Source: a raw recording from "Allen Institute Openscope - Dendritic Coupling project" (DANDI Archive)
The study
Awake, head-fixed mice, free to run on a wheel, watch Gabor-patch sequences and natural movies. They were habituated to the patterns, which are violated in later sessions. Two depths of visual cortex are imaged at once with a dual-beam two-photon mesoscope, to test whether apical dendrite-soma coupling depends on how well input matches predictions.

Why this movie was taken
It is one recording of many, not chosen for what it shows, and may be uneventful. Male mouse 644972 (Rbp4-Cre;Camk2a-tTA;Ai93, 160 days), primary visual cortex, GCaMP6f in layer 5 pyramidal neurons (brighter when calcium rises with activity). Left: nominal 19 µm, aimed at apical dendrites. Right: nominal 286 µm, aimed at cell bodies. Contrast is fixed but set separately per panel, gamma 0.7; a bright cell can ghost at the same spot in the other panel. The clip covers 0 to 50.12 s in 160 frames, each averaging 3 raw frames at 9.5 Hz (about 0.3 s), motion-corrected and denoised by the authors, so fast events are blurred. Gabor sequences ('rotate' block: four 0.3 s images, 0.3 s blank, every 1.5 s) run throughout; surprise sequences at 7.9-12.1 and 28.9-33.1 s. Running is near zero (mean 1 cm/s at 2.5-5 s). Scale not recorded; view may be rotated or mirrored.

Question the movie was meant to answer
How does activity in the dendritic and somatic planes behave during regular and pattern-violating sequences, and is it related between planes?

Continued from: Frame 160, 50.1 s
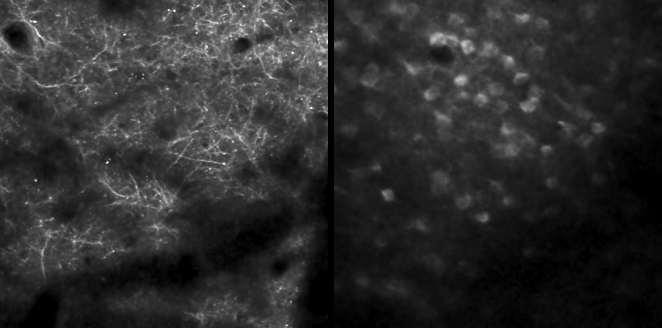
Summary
Layer 5 pyramidal neurons fire output spikes from deep somata, while their apical tufts near the pia receive feedback. Back-propagating or dendritic calcium spikes can link the two. Here single cells and branches acted sparsely. Different somata took turns, with the broadest recruitment at 0.3, 3.5 and 9.8 s, and individual cells burst strongly near 4.4, 17.7, 23.3, 27.7, 29.3, 35.6 and 40.0 s. Most tuft mesh stayed steady, but branches around one superficial vessel filled with calcium at 2.5 s and again, more widely, at 3.5 s, then fell sharply by 3.8 s. Largely different branches in the same territory flared near 37 and 48.5 s, and other dendrites at 6.0, 9.8, 13.2, 17.0, 30.6 and 35.6 s. These brief events suggest regenerative or back-propagating spikes, although shared input to several tufts remains possible. Beneath them, the averaged signal in both planes rose and fell by about 1.5 to 2.5% with each 1.5 s sequence, so the stimulus drives both planes weakly. Activity was higher in the first 12 s than later.

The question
The movie answers this partly. The largest tuft event (3.5 s) and those at 37 and 48.5 s came during regular sequences, so violation is not required. The broadest somatic recruitment of the clip (9.8 s) did fall in the first surprise period, together with one of the largest dendritic events, but bursts of similar scale occurred at 0.3 and 3.5 s. Activity in both surprise periods lay within the range of regular stretches, and the second was livelier than most regular stretches after 12 s. Two periods without a trial average cannot show or exclude a modest violation effect. The planes are related as populations: calcium onsets in one tend to fall in the same 0.3 s step as onsets in the other, more than time-shifted data predict. The pairing is inconsistent: 3.5, 9.8, 35.3 and 48.5 s show shared onset, whereas dendrites flared without a matching or prior somatic rise at 6.0, 13.2 and 17.0 s, and at 23.3 s somata fired with only small dendritic spots. Such tufts probably include many whose somata lie outside the view. No soma is traced to its tuft.

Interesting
1. The long curved dendrite that lit at 9.8 s rose only three times, at 0.9, 9.8 and 40.0 s, each time with the same mid-field soma. They could be one neuron whose tuft signal varies from faint to strong. Confidence is low to moderate, because two of the rises are weak and other cells fired at the same times. Full-rate traces over the whole session and a z-stack following the trunk would test it.

2. Branches around one vessel fired together at 2.5 and 3.5 s, but the flares near 37 and 48.5 s used mostly different branches. Several tufts probably interleave there rather than one tuft firing repeatedly. I am fairly sure the branch sets differ, less sure they are different cells. Tracing each branch in a z-stack would decide.

3. One isolated soma near the field's edge looks evenly filled throughout. It lost more than half its signal over the first 4 s or so, then stayed flat for the rest of the clip. It was probably active before the clip began and silent afterwards, with extra or nuclear indicator raising its baseline. Confidence is low to moderate; raw traces and a nuclear counterstain would distinguish these.

